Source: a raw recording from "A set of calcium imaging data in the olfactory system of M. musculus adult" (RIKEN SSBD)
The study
Two-photon GCaMP imaging in living adult mice of olfactory sensory neurons and of mitral/tufted cell dendrites in olfactory bulb glomeruli, under controlled nasal airflow and odor. Across the collection, airflow rate, odor, dilution and periodic versus continuous airflow vary; each movie is one trial.

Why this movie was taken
It is a trial with guaiacol 1:1000 and periodic airflow, one artificial sniff per 0.6 s. Odor, dilution, airflow pattern and cell type (mitral/tufted dendrites) are inferred. GCaMP (variant not recorded) reports calcium. Both panels show the same 509 x 24 µm strip, 0.66 µm per pixel. Top: fluorescence, gray, lightly smoothed. Bottom: dF/F against the 47-52 s mean, 4 µm blur: black no change, red +30%, yellow +80%, white +150% or more (clipped), blue -25%, cyan -50%. Detector offset is not subtracted; motion and bleaching are not corrected. The 207 frames, 0.106 s apart, each average 3 scans and cover 47.0-68.8 s of a 76 s recording. Stimulus times are not recorded; odor onset at about 54 s is inferred from other trials in the series. The trial was not selected for its content.

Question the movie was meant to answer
Does calcium along the strip change with the artificial sniffs and with the odor, and if so where and when?

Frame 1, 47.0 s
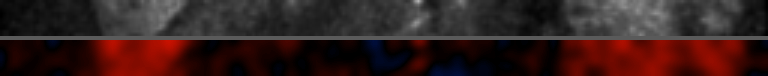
The strip crosses several glomeruli of the olfactory bulb, the neuropil balls where olfactory sensory axons expressing one receptor type release glutamate onto the dendritic tufts of mitral and tufted cells. GCaMP here probably sits in those tufts, so its fluorescence reports calcium entering through voltage-gated channels and NMDA receptors when the dendrites are driven. Periglomerular and short-axon cells, unlabelled here, shape this drive by inhibition. In other work, sensory neurons also respond to air pressure itself, the main source of breathing-locked bulb activity [PMC8007577], so some glomeruli follow sniffing without odor. The trial asks whether dendrites follow artificial sniffs every 0.6 s, and how guaiacol, expected near 54 s, alters that rhythm.

Before the odor, the tissue is already active unevenly. Calcium is roughly 15-20% above its own pre-odor mean in a sharply bounded domain about 60 µm wide near one end, and about 15% above it in a broader stretch of about 120 µm near the other, perhaps two adjoining glomeruli. These are also the brighter neuropil regions, while the tissue between stays near its mean. Such glomerulus-sized borders suggest shared input to each tuft population, probably a sniff response caught near its peak. Spontaneous bursting or intrinsic network rhythm could look the same, and one frame cannot separate them; repetition at 0.6 s would favor airflow.

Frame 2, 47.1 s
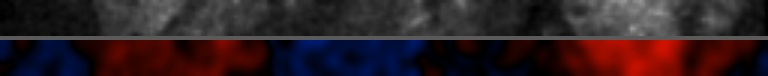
The two active glomerular regions now move in opposite directions, so they are probably not on one shared time course. In the narrow domain near one end, calcium falls to roughly half its previous excess, as expected if dendritic calcium entry has stopped and pumps and buffers are clearing it. A weak rise appears in the tissue on its inner side, while the next 100 µm or so slips slightly below its mean. At the far end, calcium climbs further in a core about 60 µm wide and weakens in the adjoining flank, supporting two separate glomeruli there.

In other work, glomeruli lock to different phases of the sniff because their sensory input and periglomerular inhibition differ in timing; that could explain this split. Still, these are one-frame changes, and slight tissue movement along the strip could produce part of them. The dip need not mean inhibition: falling below a mean that includes earlier peaks is enough.

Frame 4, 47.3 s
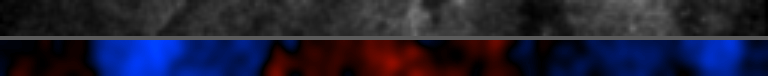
The glomeruli at both ends are now emptying of calcium while those between them fill, as expected if the tuft populations follow one rhythm at different phases. Near one end, the narrow domain goes from slightly above its mean to roughly 20% below it in about 0.2 s, and its inner neighbour falls to only 10% below, so these look like two glomeruli that decline together by different amounts. At the far end, the flank drops below its mean first and the core follows about 0.1 s later, which strengthens the case for two glomeruli there. The middle stretch, about 160 µm long, moves from below its mean to patchily above it.

Simultaneous rise and fall argue against uniform dimming, and the neuropil's landmarks stay in place, making sideways motion an unlikely main cause. Delayed sensory input or release from periglomerular inhibition could produce the middle rise. The falls probably reflect calcium clearance after the drive stops. One cycle has not yet repeated, so the link to airflow remains untested.

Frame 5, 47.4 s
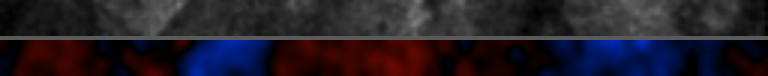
The dendrites in the narrow domain are being driven again: calcium there climbs from roughly 20% below its mean back to about the mean within one 0.1 s frame, and the tissue on its outer side rises above its own mean. Such a fast rise suggests a new volley of sensory glutamate opening calcium channels across the tuft. It begins about 0.4 s after the first high frame, as expected if the next artificial sniff will peak near 47.6 s, though one upturn is not yet a cycle.

The inner neighbour does not join but stays about 10% below its mean, across a sharp border. The two fell together but refill separately, which supports distinct glomeruli with separate inputs. At the far end the small outer flank recovers almost to its mean while the larger core stays about 10% low. The flank also fell first, so the core may simply follow the same waveform about 0.1 s later. The middle stays modestly raised. Neuropil brightens in place, arguing against lateral motion, but a focus shift remains possible.

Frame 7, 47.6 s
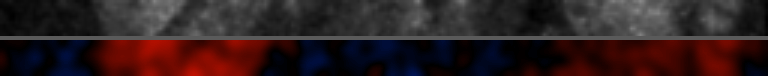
The tuft dendrites at both ends have refilled with calcium about 0.6 s after the first frame, the first repetition at the artificial-sniff interval. This favors airflow-driven input, although an intrinsic rhythm of similar period could give one match.

The glomeruli do not fill together. The narrow domain reaches roughly 15-20% above its mean first, then holds. Its inner neighbour passes from about 10% below its mean to roughly 15% above it over 0.2 s, peaking about 0.1 s later across the same oblique border. At the far end the small outer flank likewise leads and the larger core follows about 0.1 s later, more weakly. Since that flank also fell first, a fixed delay between the two glomeruli fits both halves of the cycle, probably set by when sensory input reaches each one, perhaps with periglomerular inhibition.

The middle stretch slips slightly below its mean again. It crested near 47.4 s, 0.1-0.2 s before the ends, so it runs ahead of them rather than in strict opposition. The repeat is imperfect: the inner neighbour was near its mean at 47.0 s. Its response may vary between cycles, but 0.1 s frames also catch each sniff at a slightly different phase.

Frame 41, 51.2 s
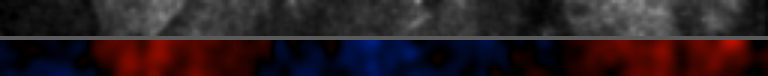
The tuft dendrites are holding a steady airflow-paced rhythm. Calcium at both ends is again roughly 10-15% above its mean 3.6 s later, after six artificial sniffs, with the middle again slightly below its mean. This strengthens the airflow reading considerably, although a respiration-linked focus shift is not fully excluded. Amplitudes look similar, so this is a stable pre-odor baseline.

In the latest cycle, the narrow domain empties over about 0.3 s to some 20% below its mean, then refills to nearly 20% above it within 0.2 s: a brief volley of sensory input, probably, followed by slower clearance. Its inner neighbour refills about 0.1 s later. At the far end, the small outermost domain likewise falls and refills ahead of the larger one beside it, so the fixed lag has held through several sniffs. The middle fills only weakly, cresting just before the ends. These border-limited delays probably reflect receptor-specific input timing, perhaps shaped by periglomerular inhibition.

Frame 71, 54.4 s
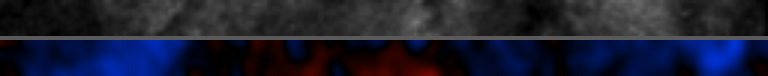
The tuft dendrites are still following the airflow rhythm, with no clear guaiacol response by 54.4 s. If the inferred onset is right, odor may not yet have reached the receptors or been transduced. In the narrow domain, calcium climbs from roughly 20% below its mean at 53.9 s to about 15% above it by 54.1-54.2 s, then is back to about 15% below at 54.4 s and still falling: the pre-odor range. Its inner neighbour again peaks about 0.1 s later.

At the far end, the small outermost glomerulus swings nearly with the narrow domain, while the larger one lags by about 0.1 s and reaches a crest of only about 5%, half that at 51.2 s. Crests this small occurred in earlier sniffs, so its drive has not clearly weakened. The middle again rises while the ends are low.

Filling still takes about 0.2 s, while emptying has run for 0.2 s and is not finished, so clearance remains the slower step. Resolving either needs a fast GCaMP and brisk calcium extrusion; airflow- or breathing-linked focus shift could contribute.

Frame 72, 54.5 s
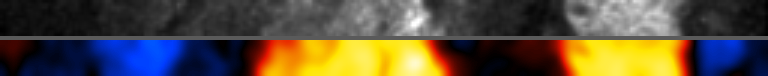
Guaiacol has probably just reached its receptors. In a single 0.1 s frame, calcium surges in two sharply bounded places: the middle stretch, over about 120 µm, goes from near its mean to about 80% above it on average and up to 130% at its strongest spot, and the larger far-end glomerulus, about 80 µm wide, goes from slightly below its mean to roughly 75-100% above. That far exceeds the ±20% airflow swings, and the onset fits the inferred time. Synchronous sensory glutamate probably depolarized these tufts enough to open calcium channels widely.

The narrow domain and the small outermost glomerulus stay roughly 20% and 15% below their means, still in their airflow trough. Strong airflow following therefore does not predict the odor response; receptor tuning probably does. Their low calcium need not mean lateral inhibition yet.

Silent tissue directly beside bright tufts argues against a focus shift. Within the middle, a weaker edge and a stronger spot suggest more than one glomerulus. One frame cannot show whether the drive will repeat with each sniff.

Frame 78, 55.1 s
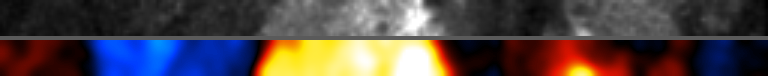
Guaiacol now drives the middle tufts sniff by sniff: calcium peaks at 54.6-54.7 s, drains to about 15-20% above its mean by 55.0 s, then jumps back to about 105% on average and past 150% in the strong spot within one frame, about 0.6 s after the first surge. This favors a new volley of sensory glutamate with each inhalation.

The larger far-end glomerulus peaked higher, reaching 150% or more, yet empties to its mean by 55.0 s and has not refilled with the middle. Its second volley is delayed or weaker, perhaps through receptor adaptation or presynaptic inhibition. A small spot at its inner edge drains more slowly and refills with the middle, so it may belong to a different tuft population.

The narrow domain misses its expected airflow peak near 54.7-54.8 s, staying about 15% below its mean instead of rising 15-20% above it, then sinks to about 27% below, deeper than any pre-odor trough. Its inner neighbour crests normally once, then falls to about 15% below. The small outermost glomerulus crests as usual, so the loss is local. This now suggests odor-evoked suppression. Periglomerular or short-axon inhibition could do it, as could reduced sensory input: in other work, suppressed calcium in these cells is usually matched by less glutamate arriving, at least in awake mice [PMC8059884].

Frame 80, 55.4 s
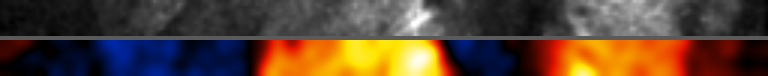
The larger far-end glomerulus now receives its second guaiacol volley, about 0.1 s after the middle tufts and weaker. Its calcium jumps in one frame from near its mean to about 50-60% above, against more than 150% on the first sniff, then holds. So the volley I left open as delayed or weaker is both. Both glomeruli surged within the same frame at onset, so the lag is new; receptor adaptation or presynaptic inhibition of sensory terminals could both slow and shrink the drive.

The middle tufts hold for a frame, then begin clearing calcium, most quickly at their weaker outer edge, while the strong spot stays above 100%.

The narrow domain climbs only from about 27% to 11% below its mean when its airflow crest is due, and its inner neighbour also stays about 5% low. A second missed crest strengthens the case for suppression. The small residual upturn suggests that some airflow input still arrives, either reduced at its source or opposed by inhibition, whereas the small outermost glomerulus reaches about 10% above its mean, close to its usual crest.

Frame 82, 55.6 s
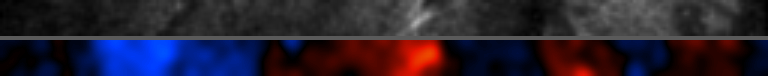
The odor-driven tufts are between volleys, clearing the calcium from their second guaiacol sniff. Over about 0.2 s the middle stretch falls from about 65% above its mean to 5-10%, and its strong spot from near 120% to about 30%. The larger far-end glomerulus filled later but empties just as soon, from 50-60% to near or slightly below its mean. Its second volley is therefore shorter as well as weaker, as expected if its drive starts late but ends with the same inhalation. The spot at its inner edge again keeps more calcium than its surroundings, supporting a separate tuft population.

The narrow domain sinks from about 11% to 23% below its mean and, as its last trough of about 27% showed, its floor now lies somewhat below the pre-odor floor of about 20%. Guaiacol thus mainly removes its airflow crests, which have dropped by nearly 30 points, and lowers the floor by less than 10. That points chiefly to weakened phasic drive, from reduced sensory input or presynaptic inhibition of its terminals, with perhaps a smaller loss of tonic drive. The small outermost glomerulus stays slightly raised, arguing against a uniform focus loss.

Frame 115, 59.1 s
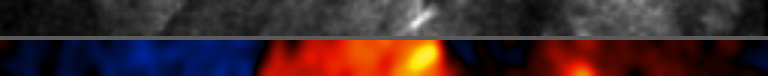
Guaiacol still drives the middle tufts with each sniff, undiminished about 4 s after onset: every volley has reached 105-120% on average. In this cycle their calcium jumps in one frame from about 15% above its mean to 110%, and to 150% or more in the strong spot, holds about 0.1 s, then drains. Odor delivery has therefore not run down.

The larger far-end glomerulus lost most of its response at once, from nearly 150% on the first sniff to about 55% on the second, then settled slowly to 25-30%. It now swings from 20% below to about 25% above its mean, still twice its airflow swing, and fills 0.1-0.2 s after the middle. Fading here alone suggests glomerulus-specific receptor adaptation or presynaptic inhibition; in other work, glutamate input itself often adapts across sniffs [PMC8059884]. The spot at its inner edge fills with the middle to about 100%, strong evidence for a separate tuft population.

The narrow domain cycles from about 20% to 7% below its mean. Its floor has returned to the pre-odor level and its crests have crept up from about 11% below, so suppression persists but is easing. The inner neighbour stays about 10% low. The small outermost glomerulus now barely swings, from 7% below to 3% above its mean, so guaiacol has flattened its rhythm too. Tissue that does not respond keeps its fluorescence, so bleaching is not the cause.

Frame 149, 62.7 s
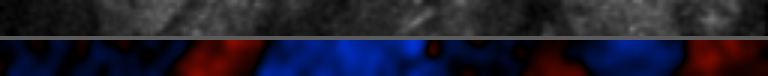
The guaiacol response has ended, and the glomeruli let go of it at different speeds. The middle tufts and the larger far-end glomerulus took full volleys until 60.0-60.1 s. On the next sniff the far-end glomerulus and the spot at its inner edge failed to fill, and the far-end glomerulus sank about 25% below its mean, so odor delivery probably stopped between 60.1 and 60.6 s. The middle instead tapered over successive sniffs, to about 65, 45 and 15% above its mean, then to 5% by 62.4 s. Its receptors are probably sensitive enough to answer the last clearing odor.

The narrow domain was released within that same sniff: its crest jumped from just below its mean to about 20% above it at 60.8 s, slightly past its pre-odor height. Its inner neighbour and the small outermost glomerulus recovered with it. This happened while the middle was still strongly driven, so activity in the middle alone does not explain the suppression. Falling odor at the narrow domain's own receptors, or loss of inhibition recruited by other glomeruli, fits better. The full recovery also rules out bleaching.

The narrow domain's crest has since slipped to about 10%. The middle now swings from about 15% below its mean to just above it, a deeper trough than before odor, and the larger far-end glomerulus stays about 10% low. Both suggest a post-odor undershoot, perhaps from lingering inhibition, hyperpolarization after strong firing or tired sensory terminals.

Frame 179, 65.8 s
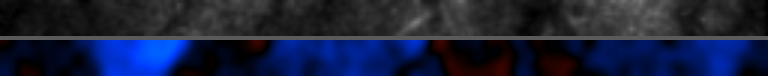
The tufts remain on the airflow rhythm about 3 s later, but are moving away from their pre-odor pattern rather than back to it. The middle tufts crest higher sniff by sniff, from about 3% above their mean near 63 s to about 16% at 65.4 s, and the strong spot, dominated by an oblique process, from about 10% to 40%, with up to about 65% in the process itself. These are far below the odor volleys but several times the pre-odor crests. Steady growth fits poorly with trace guaiacol, which should wash out; recovery of tired sensory terminals or a slow rise in excitability after odor fits better. Their trough still sits 10-15% below the mean.

The narrow domain refills about 0.1 s later, but its crest has declined from about 10% to its mean, and it then sinks about 20% below. The small outermost glomerulus loses its crest in parallel. Unresponsive tissue keeps its fluorescence, so weaker airflow input or growing inhibition is likelier than bleaching. The inner neighbour still follows at about +10%.

The larger far-end glomerulus climbs out of its undershoot by about 63.5 s and crests about 9% above its mean at 65.6 s, though crests vary between sniffs, so its airflow drive has returned.

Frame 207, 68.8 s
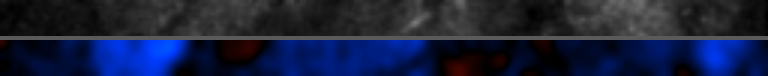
The tufts end the trial on a stable airflow rhythm that still differs from the pre-odor one. The middle tufts climb from about 10% below their mean to nearly 25% above it over two frames, with the strong spot near 40% at 68.4 s, then empty by 68.7 s. Their crests have held at 20-27% since 66.6 s, four to five times the pre-odor height, so the enhancement has reached a plateau. Lasting excitability or stronger airflow input fits this better than trace guaiacol, which should fade; phase cannot decide, because the middle also rose during the ends' troughs before odor.

The narrow domain fills 0.1-0.2 s later, from nearly 25% below its mean to about the mean, and drains again. It still follows each sniff, but its crest is weak, while its inner neighbour follows at about 10%. The small outermost glomerulus has shifted the same way, swinging from nearly 20% below its mean only up to it. The larger one beside it, briefly raised at 68.2 s, then stays about 5% low and barely swings, supporting variable drive between sniffs.

Overall, airflow paces several glomeruli; guaiacol strongly recruits two regions, one fading, while suppressing the airflow crests of the narrow domain and its inner neighbour.

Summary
Olfactory sensory axons drive mitral/tufted tufts within each glomerulus, and GCaMP, probably in those tufts, reports the resulting calcium entry. From 47.0 to about 54.4 s, airflow alone paced the glomeruli: calcium near both ends swung up to about 20% around its mean every 0.6 s, with neighbours lagging by just under 0.1 s and the middle weakly leading by about 0.15 s. At 54.5 s guaiacol probably reached its receptors, and the middle tufts and the larger far-end glomerulus surged within one frame. The middle then received an undiminished volley of 105-120% with each sniff until 60.0 s. The far-end response fell from nearly 150% to about 55% on the second sniff and to about 25% later. The narrow domain and its inner neighbour kept a reduced rhythm with crests below their means. Between 60.1 and 60.8 s the far-end volleys stopped and the narrow domain rebounded, while the middle tapered over about three more sniffs. After an undershoot near 62-63 s, the middle followed airflow more strongly than before odor until the end, as the narrow domain's crests declined again. Guaiacol thus recruited some glomeruli and reversibly damped others.

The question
Largely yes for where and when, partly for cause. Calcium follows the 0.6 s sniff interval before odor, mainly near both ends. With odor, it rises abruptly at 54.5 s in the middle stretch and the larger far-end glomerulus, while the narrow domain loses its crests. Sniff-spaced volleys last about 6 s at the far end and 7 s in the middle, then give way to a weaker rhythm. Stimulus times are missing, so phase against airflow and odor timing cannot be measured; the responses suggest arrival near 54.5 s and removal near 60.1-60.6 s. Landmarks hold their place and unresponsive tissue keeps its fluorescence, so sideways drift and bleaching explain little. Small focus shifts could contribute to the airflow swings, but not readily to the sharply bounded odor surges.

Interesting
1. Airflow following in the middle tufts strengthens after odor. Crests of about 5% before odor are near 3% at 63 s, then grow to 20-27% by 66.6 s and hold. Growth argues against fading traces of guaiacol and for recovering terminals or lasting excitability. The change is clear in this trial, its cause is not. Repeat with clean-air blanks and faster odor washout.

2. Two glomeruli with synchronous onset adapt and end differently: the larger far-end one loses most of its response after one sniff and stops abruptly, while the middle neither fades in odor nor stops at once. Receptor adaptation, presynaptic inhibition and different odor sensitivity could explain this. In other work, glutamate input itself often adapts across sniffs [PMC8059884]. I am confident of the difference, not the mechanism. Image calcium in sensory terminals with and without GABA-B blockade, across dilutions.

3. The narrow domain's crests fall from about 17% above its mean to 11% below, its floor by only 5-8 points at first, and it rebounds within one sniff when the far-end volleys stop, although the middle is still driven. So the middle alone does not explain the suppression; reduced sensory input or inhibition recruited elsewhere could. In awake mice, suppressed calcium in these cells is usually matched by less glutamate [PMC8059884]. I am confident of the suppression and its release, not the source. Pair glutamate imaging with tuft calcium, silence periglomerular or short-axon cells, and include odor-free trials to test the later decline.

